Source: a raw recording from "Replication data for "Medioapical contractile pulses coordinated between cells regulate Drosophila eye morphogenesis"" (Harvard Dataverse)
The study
The authors film the developing Drosophila eye (retina) by confocal microscopy with fluorescent cytoskeletal markers. The deposit holds time series used for the core figures; the files listed include control eyes, eyes overexpressing Rho1, and laser ablations of the medioapical network of a tertiary lattice cell.

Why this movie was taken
It is eye 2 of the Rho1 overexpression condition (UAS-Rho1, with Gal80ts, a temperature-sensitive repressor generally used to time Gal4-driven expression), to set beside controls with no overexpression. Grey is Utr-GFP, which reports F-actin; Rho1 and myosin are not shown. Single panel, 570 by 551 pixels at 0.085 µm per pixel (about 48 by 47 µm). There are 170 frames, 6.136 s apart, from 0 to 1037 s. No stimulus during filming is stated; the driver, developmental age and time since induction are not given. The authors processed and flattened the images, so depth information is lost. One linear contrast was applied; brightness cannot be compared between movies.

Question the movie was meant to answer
How do F-actin and cell shape behave over time in a developing eye overexpressing Rho1, compared with control?

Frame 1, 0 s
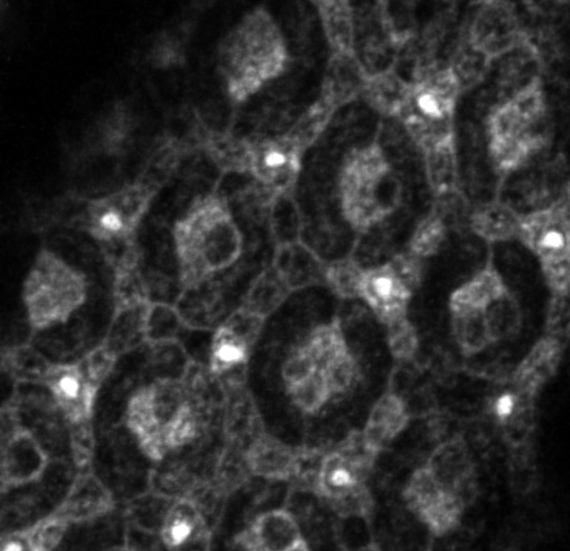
This is the apical surface of the developing fly retina, an epithelium of repeating ommatidia. In each unit, cone cells form an actin-rich core wrapped by two primary pigment cells, whose paired contacts run as thin lines from the core's opposite ends. Lattice cells (secondary and tertiary pigment cells) and bristle groups fill the spaces between units; the intensely labelled spots at many lattice corners are probably the bristles' dense actin.

In such epithelia, Rho1 activates Rok, and so myosin II, and the formin Diaphanous, which builds actin filaments. Contractile actomyosin at junctions and across the medioapical surface works against adhesion and neighbour tension, and in normal retinas lattice cells contract and expand in pulses. Excess Rho1 should shift that balance; here only F-actin and shape can report it.

At the start the epithelium is intact and the cell types are recognizable. F-actin is meshlike across cone and lattice apices but sparse in the primary cells. The cone clusters are uneven: some contain rounded, actin-poor apices ringed by F-actin beside actin-rich neighbours. Lattice cells vary in size and sit as small polygons in places rather than a single neat row. Excess Rho1 could cause this, but so could incomplete patterning or the flattened projection, and one frame cannot show contraction.

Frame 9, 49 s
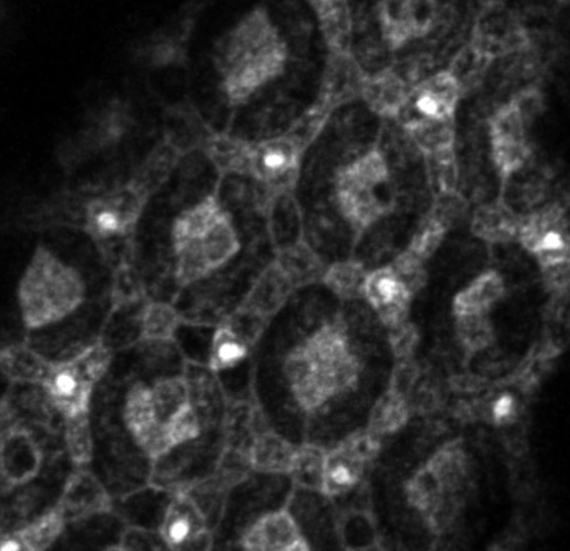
Neighbouring cells are remodelling their apical F-actin independently within tens of seconds, so this looks like local actomyosin activity rather than one tissue-wide contraction. Near a bristle on the left side of the lattice, a small polygonal lattice cell that began actin-poor shrinks from about 8 to 5 µm² as its apical F-actin nearly doubles, while the cell between it and the bristle, already actin-poor, widens into a larger triangle. This is what a contracting medioapical network pulling on a more relaxed neighbour would produce, though myosin and tension are not visible.

Cone cells change too. In one cluster, the rounded, ringed apex gradually fills with meshwork and becomes angular; in the central cluster, separate actin-poor pockets merge into a more even mesh. The uneven cone actin seen at the start is therefore at least partly a transient state, not fixed mispatterning.

Cone apices also fade in two ommatidia near the tissue edge, but a core appearing at the opposite margin suggests a focal shift may contribute. Whether excess Rho1 drives these dynamics needs the control.

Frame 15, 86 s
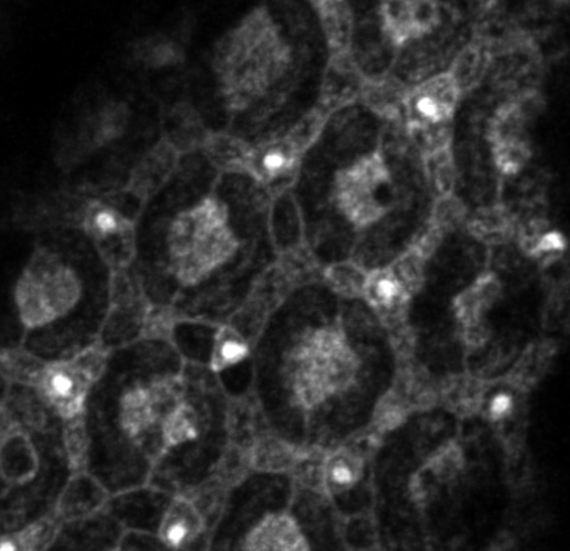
Some lattice cells that were rich in F-actin at 49 s now lose it and open, the relaxing half of the cycle. The elongated lattice cell beside the bristle right of the central ommatidium goes steadily from a narrow, dense strip to a broader, sparser mesh, and the small cell on that bristle's other side clears into an outlined lens shape. Disassembly of the medioapical network, probably as Rho1–Rok activity drops locally, would let neighbours stretch these cells. A nearby cone core keeps its strong F-actin, so focal drift alone is unlikely.

The cells beside the left-hand bristle stay actin-poor, so their opening is sustained. Near the lower tissue edge, a ringed, hollow cell fills with meshwork while an actin-poor gap opens between it and its bristle.

Cone F-actin also redistributes: one core separates into two dense patches and another loses its pointed tip. Overexpressed Rho1 therefore has not locked these cells into constant actin accumulation, although focus may contribute to fading at the tissue edge.

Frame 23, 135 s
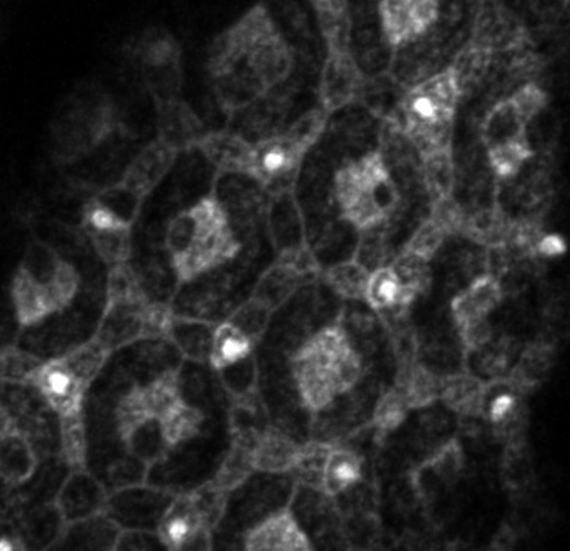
Individual cone cells are now losing their medioapical F-actin while cone cells touching them keep theirs, so the meshwork turns over cell by cell within a cluster. In the ommatidium left of centre, one cone apex clears from about 98 s into a rounded, ringed pocket. One cell in the cluster at the left edge and one in the cluster left of the lower bristle do the same, and near the right edge a ring opens above a dense patch. The topmost complete cluster, evenly filled before, also starts to release, with a lower cell clearing from about 117–123 s. Local actin disassembly, probably with reduced contractility, would leave junctional F-actin as the ring. Intact neighbours argue against focus alone, though doming is possible. The cluster cut by the upper margin does the reverse, filling its hollows.

In the lattice, the actin-poor triangular cell beside the left-hand central bristle regains mesh, so its opening was reversible, while the lens-shaped cell beneath that bristle stays actin-poor. At the upper-left bristle, one adjoining cell clears while the other fills, an opposite-phase exchange suggesting local control or mechanical coupling. Myosin and tension remain unseen, so how excess Rho1 alters this cycling is unresolved.

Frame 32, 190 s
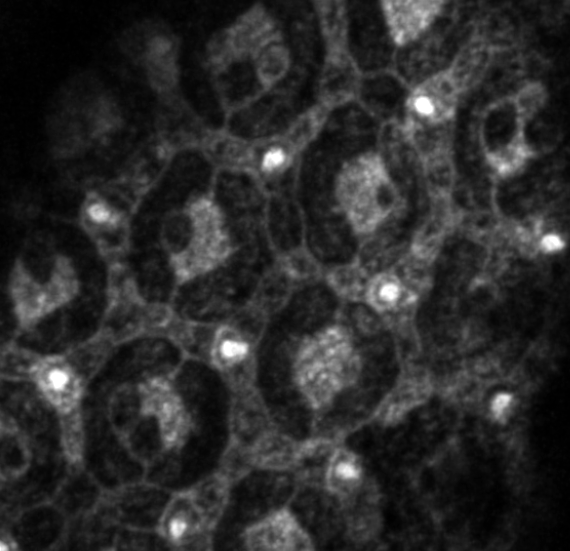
Cone cells are releasing their medioapical F-actin one after another, leaving junctional F-actin around rounded apices. In the lower-left ommatidium, the cone cell beside the already open pocket loses its mesh from about 147 s and is a second ringed pocket by 184 s, while a neighbour keeps its dense actin. In the topmost complete cluster, the release under way at 135 s deepens: the lower cell becomes a dark pocket by about 160–172 s and a smaller ringed apex forms beside it, although both had been filled with mesh at 49 s. Local disassembly, probably with lower Rok–myosin activity, would let these apices round up.

Lattice cells go both ways. The lens-shaped cell below the bristle between the lower-left and central ommatidia, actin-poor at 135 s, fills with mesh from about 147 s and loses its open outline. The open cell at the upper-left bristle also fills, while a cell beside the upper-right bristle darkens and opens.

At the lower right, cone cores and surrounding outlines fade together, suggesting focal drift rather than disassembly.

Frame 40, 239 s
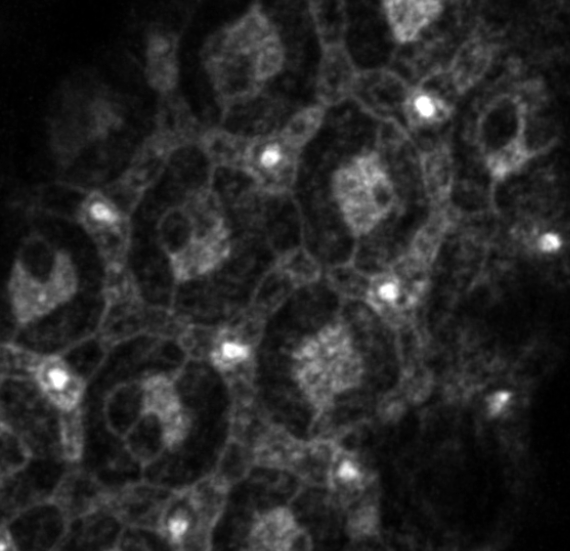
The actin cycle reverses in some cells within a minute. The lattice cell beside the upper-right bristle, which had opened by 190 s, refills with F-actin mesh from about 221 s, while the tissue just below that bristle clears and leaves a narrower, denser lattice strip. Such opposite changes around one bristle would fit a contracting apex stretching a relaxing neighbour. The refilling cell does not obviously shrink, though, so assembly may precede contraction or meet resistance.

Cone cells are also out of phase. In the topmost cluster, the smaller hollow refills and the larger one begins to regain mesh, so these cells are completing a clear-and-refill cycle of about two minutes. In the ommatidium left of centre, the upper cone apex thins sharply by 233–239 s while the lower one stays dense. The two lower-left pockets remain open with crisp junctional rings, so the low-actin state can last.

Near the lower-left bristles, several lattice cells open into actin-poor polygons, probably by disassembly of their medioapical networks. Fading at the right edge still looks partly focal.

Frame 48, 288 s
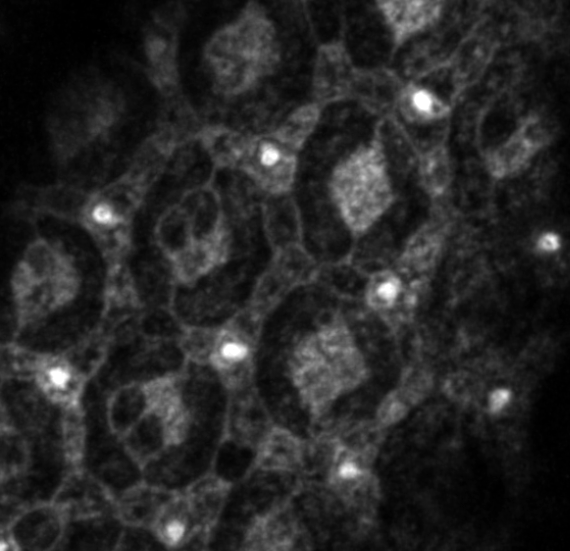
Contraction and relaxation are now sharply partitioned between touching lattice cells. Under the upper-right bristle, the narrow strip noted earlier condenses by 264–288 s into a compact, actin-rich cell, while the zone between it and the bristle opens into an actin-poor triangle. That would fit a contracting medioapical network stretching a relaxed neighbour, although tension is unseen and the triangle's borders are faint. Between the lower-left and bottom ommatidia, one lattice cell loses its mesh from about 258 s and stays empty, as the adjoining cell becomes a dense, well-defined polygon.

Cone cells continue out of phase. In the ommatidium left of centre, the thinning cone apex becomes a second ringed pocket, probably because its medioapical actin disassembles while the junctional belt persists. The left-edge cluster instead refills its pocket, mostly after 270 s. In the ommatidium just left of the upper-right bristle, a small ringed gap in the core, actin-poor since the start of the movie, gains mesh and closes. The lower-left pockets persist, so hollow states differ widely in duration. Fading of the bottom core could be focal.

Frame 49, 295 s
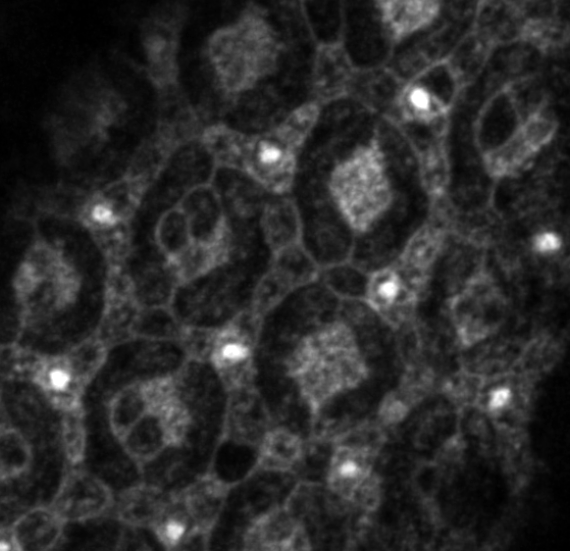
The tissue itself has probably changed little in these six seconds. A shift in the imaged plane now reveals cells that were already there: near the right edge a whole cone cluster appears with its surrounding primary cells, another ommatidium's outlines emerge below it, and junctional F-actin sharpens across much of the field at once. Cells could hardly build so many aligned junctions in one frame interval. This supports the focal explanation for the earlier fading at the lower right.

The newly visible cone cluster has an actin-poor centre bordered by denser F-actin, so uneven cone actin extends there too. Cone pockets left of centre and at lower left survive the shift, as does the empty lattice cell, supporting real low-actin states, although the lower-left pockets' apparent size changes with plane, as domed apices would.

Beside the upper-right bristle, an open, ringed cell comes into view, while the triangle below looks smaller and less straight-sided, so part of that triangle's apparent shape depends on depth.

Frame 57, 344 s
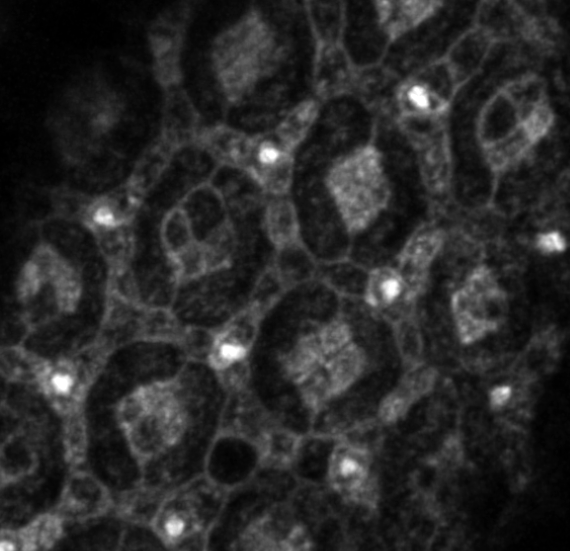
The lower-left cone cells end their long low-actin state: the upper pocket loses its open outline by about 319–325 s and the lower one shrinks and largely fills by 344 s, giving a more continuous core. These cells had stayed open for over two minutes, so excess Rho1 has not prevented recovery; probably local actin assembly, perhaps with renewed Rok–myosin activity, rebuilds the mesh.

Elsewhere cone cells diverge. The left-of-centre cluster keeps its pockets while its lower actin thins, and the left-edge cluster opens a gap. In the central cluster, the mesh separates into patches along dark seams by 337–344 s, probably marking individual cone apices.

The empty lattice cell between the lower-left and bottom ommatidia widens from about 13 to 18 µm² and rounds, and another small cell nearby clears. Rounding suggests an apex with little internal contractility bulging or expanding, rather than being stretched along one axis. A ringed lattice cell at the lower-left edge instead fills densely. The right-hand core's gradual sharpening may be partly focal.

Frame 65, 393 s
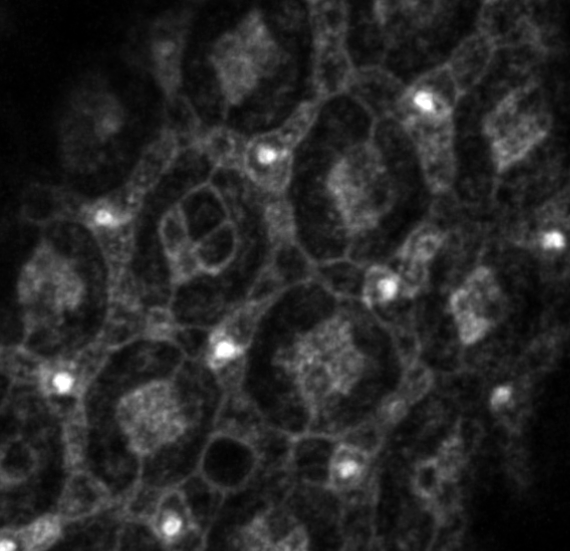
Cone cells are still exchanging medioapical states, with release and recovery running side by side. In the left-of-centre ommatidium, a third cone cell loses its mesh and becomes a ringed pocket by about 368 s, beside two already open, leaving dense actin mainly in the lower-left part of the cluster. The upper-right cluster does the opposite: its large pocket shrinks from about 362 s and is filled by 387–393 s, probably as local assembly rebuilds the medioapical network. The left-edge cluster also closes its gap.

In the ommatidium just left of the upper-right bristle, the core thins from about 368 s, mainly on the side facing that bristle. The lattice cells alongside meanwhile gain mesh, which argues for disassembly over simple fading.

Those lattice cells erase the actin-poor triangle under the bristle by 374 s, forming a continuous wedge. The round, empty lattice cell persists, so release can be sustained in one lattice cell while reversing within minutes elsewhere. Whether excess Rho1 prolongs such states needs the control.

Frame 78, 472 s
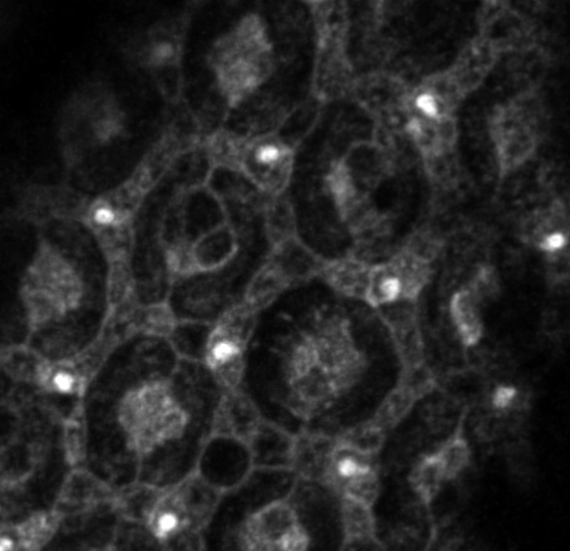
Cone cells beside the upper-right bristle complete the release that began as thinning at 393 s, and not together. One clears to a dark pocket by about 405–417 s, then an adjacent cell becomes a sparse, ringed apex by 430 s, while a third keeps a dense strip of F-actin. In the ommatidium right of centre, the outer part of the cone core drops out, leaving a dense crescent, and the central cluster thins to a faint, patchy mesh around 442 s while the lower-left core stays dense. Persistent actin in touching cells points to local medioapical disassembly, probably with lower Rok–myosin activity, although fading of the upper-right core may be focal.

Lattice cells trade states too. The actin-poor cell left of the bristle right of centre fills from about 436–448 s, as the cell beneath that bristle stays open. Near the lower bristle, one cell refills while its neighbour clears, consistent with local control or mechanical coupling.

The round, empty lattice cell persists. In the left-of-centre ommatidium the upper and lower-right cone pockets stay crisp; the left one, the first to open, has only a faint ring but does not refill. Excess Rho1 thus coexists with both lasting release and cycling.

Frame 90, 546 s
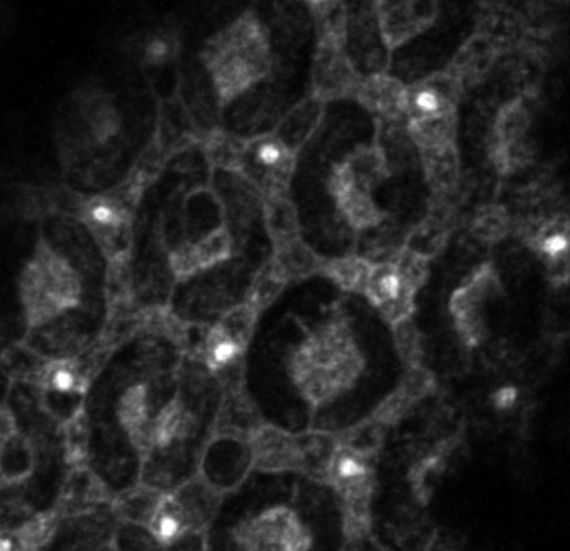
Cone cells now swap states within and between clusters. In the left-of-centre ommatidium, the lower-right ringed pocket, open for a little over two minutes, begins filling around 497 s and by about 522–546 s is a dense, straight-edged apex, while the upper and left apices stay actin-poor. Probably local assembly rebuilds the medioapical network, and renewed contractility turns a rounded apex angular. The lower-left core does the opposite: a cleft opens from about 509 s and leaves two dense patches by 546 s. In the cluster cut by the lower-left margin, an already hollow cone apex gains a crisper F-actin ring.

The central cone cells lose their seams and patches and form a compact, even mesh by 534 s, consistent with assembly and perhaps modest contraction.

Lattice cells recover beneath the bristle right of centre and beside the round, empty cell, whereas a cell below the left-hand bristle opens. The round cell stays empty despite its neighbour's refilling, so recovery is not simply shared across contacts. The cluster emerging at the upper margin is probably focal.

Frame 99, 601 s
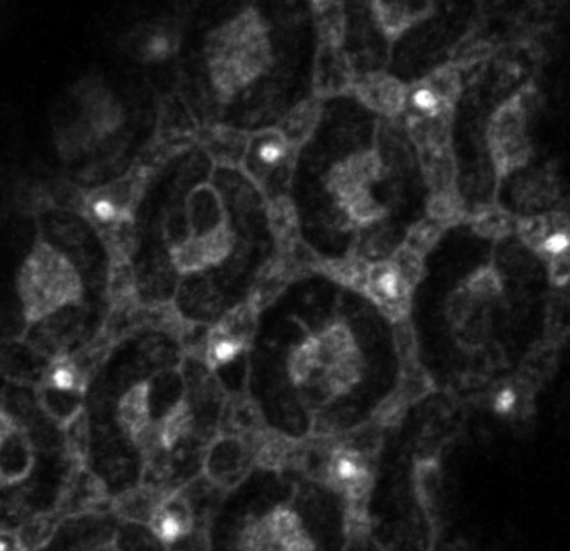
The central cone cluster resumes releasing its F-actin soon after reaching its compact, even state. A dark seam separates one lobe by about 583 s, and the lower part is thin by 601 s, so the earlier assembly was only one phase of the cycle. In the ommatidium right of centre, the dense crescent fades stepwise from about 565 s to a bright tip over faint, ringed apices. The surrounding lattice outlines sharpen meanwhile, favouring local disassembly, although a plane shift may contribute. The lower-left cleft widens into a rounded pocket between two actin-rich patches.

The round, empty lattice cell finally recovers: it shrinks from about 19 µm² at 540 s to 15 µm² by 589 s and has sparse mesh by 601 s, more than five minutes after clearing. Renewed assembly and contractility probably shrink its apex. A cell beneath the nearby left-hand central bristle opens into an actin-poor triangle. A lattice cell can therefore reverse even a release this long under excess Rho1, but only the control can show whether its duration is abnormal.

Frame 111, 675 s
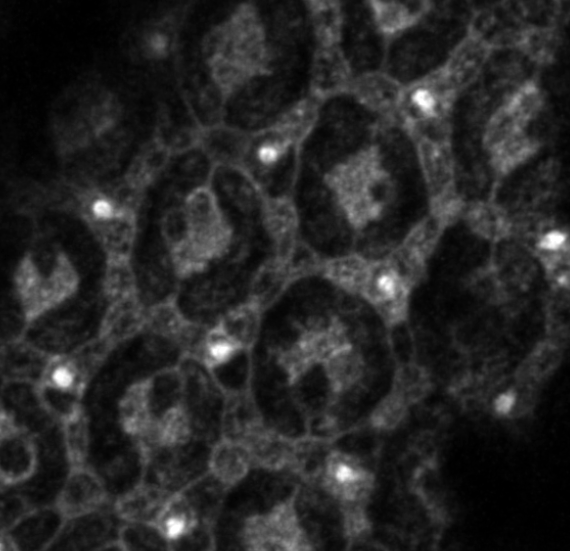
One of the long-lived low-actin cone apices is now recovering while other cone cells begin releasing. In the left-of-centre ommatidium, the upper ringed pocket, open for about six minutes, narrows from about 638 s and by 675 s is a small ring largely filled with mesh. Local assembly probably rebuilds its medioapical network, with renewed contractility drawing the apex in. The cone cell on its left does not follow: it remains a ringed, actin-poor apex, as it has since about 120 s, so two touching cells recover independently. The lower-left pocket also shrinks as mesh bridges its two dense patches.

In the central cluster, the thin lower part becomes a distinct actin-poor pocket from about 626 s. The left-edge cluster, compact at 601 s, opens a notch at its upper end from about 638 s. Dense F-actin persists beside both, so these look like cell-specific disassembly.

The formerly empty round lattice cell is now a smaller, mesh-filled apex of about 6–8 µm², while the triangle beneath the left-hand central bristle stays open and a small lattice cell right of the central ommatidium clears. The core right of centre nearly disappears, but its surrounding outlines blur too, so focus probably contributes.

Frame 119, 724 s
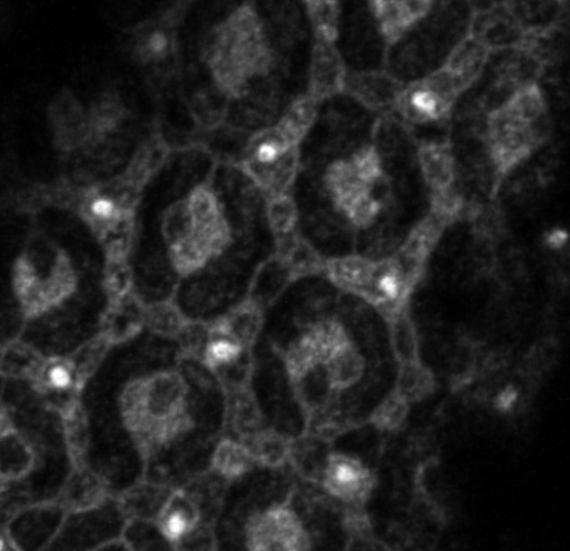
Several lattice cells finish their low-actin phase while others begin one, so the cycle keeps turning over cell by cell. The triangle beneath the left-hand central bristle fills with mesh between about 706 and 724 s. The formerly empty round cell goes past simple recovery, becoming a dense, angular polygon, as expected if its rebuilt medioapical network now pulls on its junctions. Conversely, the lattice beneath the upper-right bristle opens a dark slot from about 693 s, and a cell at the upper-left border of the central ommatidium clears by 700 s. Nearby lattice mesh persists, favouring local disassembly.

Cone cells vary too. The lower-left core closes around its shrinking pocket, which gains sparse mesh. The central pocket narrows, although a neighbouring cone cell becomes a ringed apex. The left-edge notch instead rounds into a ringed pocket.

At the right edge, bristle, lattice and primary-cell signals fade together, probably from focal drift. Refilling and condensation show that cells overexpressing Rho1 can still reassemble actin after prolonged release.

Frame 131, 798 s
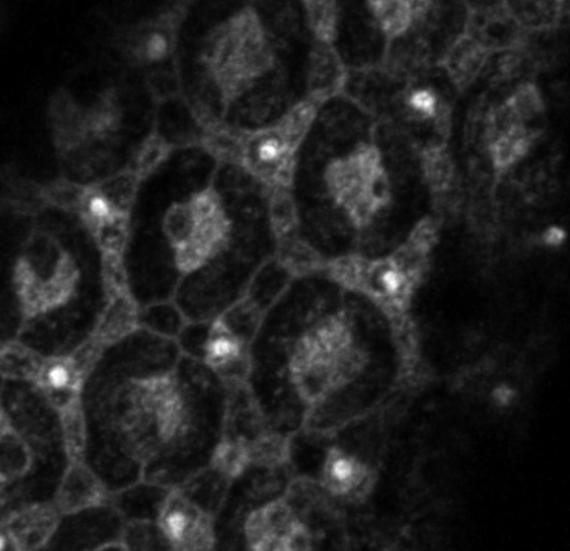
Lattice cells around the left-hand central bristle are trading low- and high-actin states. Two small cells on its upper-left side lose their mesh from about 761 s and by 798 s are outlined, actin-poor polygons, while the lattice cell just to their left fills and loses its dark gap. Probably one medioapical network assembles and pulls as its neighbours' networks disassemble and yield, though tension is unseen. Beside the upper-middle bristle, an adjoining lattice cell also fills, its F-actin about tripling, while an actin-poor cell farther left stays open.

Cone cells continue cycling. The lower-left cluster closes its pocket by about 749 s, but its left half then thins, leaving a dense strip on the right by 785–798 s; persistent actin there favours cell-specific disassembly. The central cluster's pocket shrinks to a small gap, and its ringed neighbour loses its outline. The left-edge pocket persists, as does the left ringed apex of the left-of-centre cluster, now actin-poor for about eleven minutes.

Around the upper-right bristle, lattice mesh and outlines fade together, probably largely from focal drift, although the nearby core's upper part thins more than its lower part. Excess Rho1 still has not synchronized the tissue.

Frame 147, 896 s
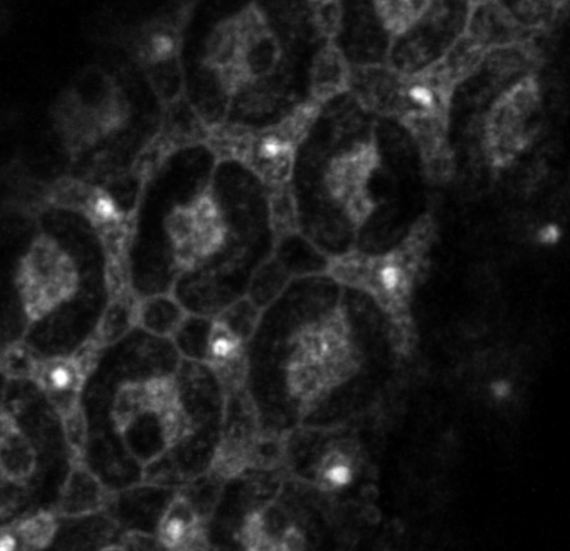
Cone cells are releasing medioapical F-actin in some clusters and rebuilding it in others. In the ommatidium just left of the upper-right bristle, a pinhole at the core's edge widens from about 828 s into a dark, rounded notch by 865 s, while the touching cone cells stay dense. A pocket opens in the lower-left cluster by about 828–847 s as its thinned left side regains mesh, and the topmost cluster gains a ringed pocket. Meanwhile the left-edge pocket fills, and the left-of-centre apex that had been actin-poor since about 120 s regains mesh by 896 s, ending a release of more than twelve minutes. Probably each cell disassembles or rebuilds its own network, with junctional actin left outlining the open apices.

In the lattice, the cell between the left-of-centre ommatidium and the bristle right of centre clears into an actin-poor triangle by 865–877 s. The upper small cell beside the left-hand central bristle becomes rounder and regains sparse mesh; its neighbour stays open.

Mesh and outlines around the upper-right bristle return together by about 847 s, supporting focal drift for their earlier fading.

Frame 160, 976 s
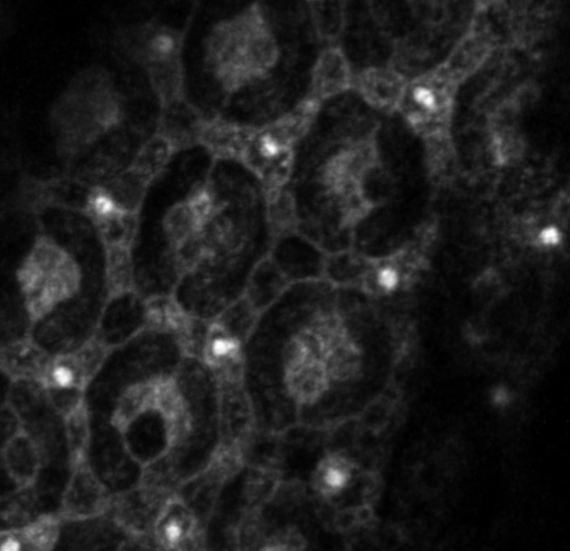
Touching lattice cells again exchange actin states beside the left-hand central bristle. The two small cells on its upper-left side, actin-poor since about 798 s, fill by 920–933 s and then condense into a dense strip. The lattice cell to their left does the reverse, clearing into a dark, outlined polygon by 933–951 s. Probably two medioapical networks reassemble and pull while a third disassembles and yields, reversing the 798 s arrangement.

Cone cells also alternate. The topmost cluster's ringed pocket fills by about 963 s, whereas the left-of-centre core, recently refilled, thins from about 951 s to a small dense remnant. The lower-left pocket grows larger and crisper beside dense neighbours, favouring local release. The central core separates into lobes again.

The open triangle by the bristle right of centre persists, and the adjoining cell also loses mesh. At the right edge a bristle brightens as the cone core fades, so a focal shift probably contributes there.

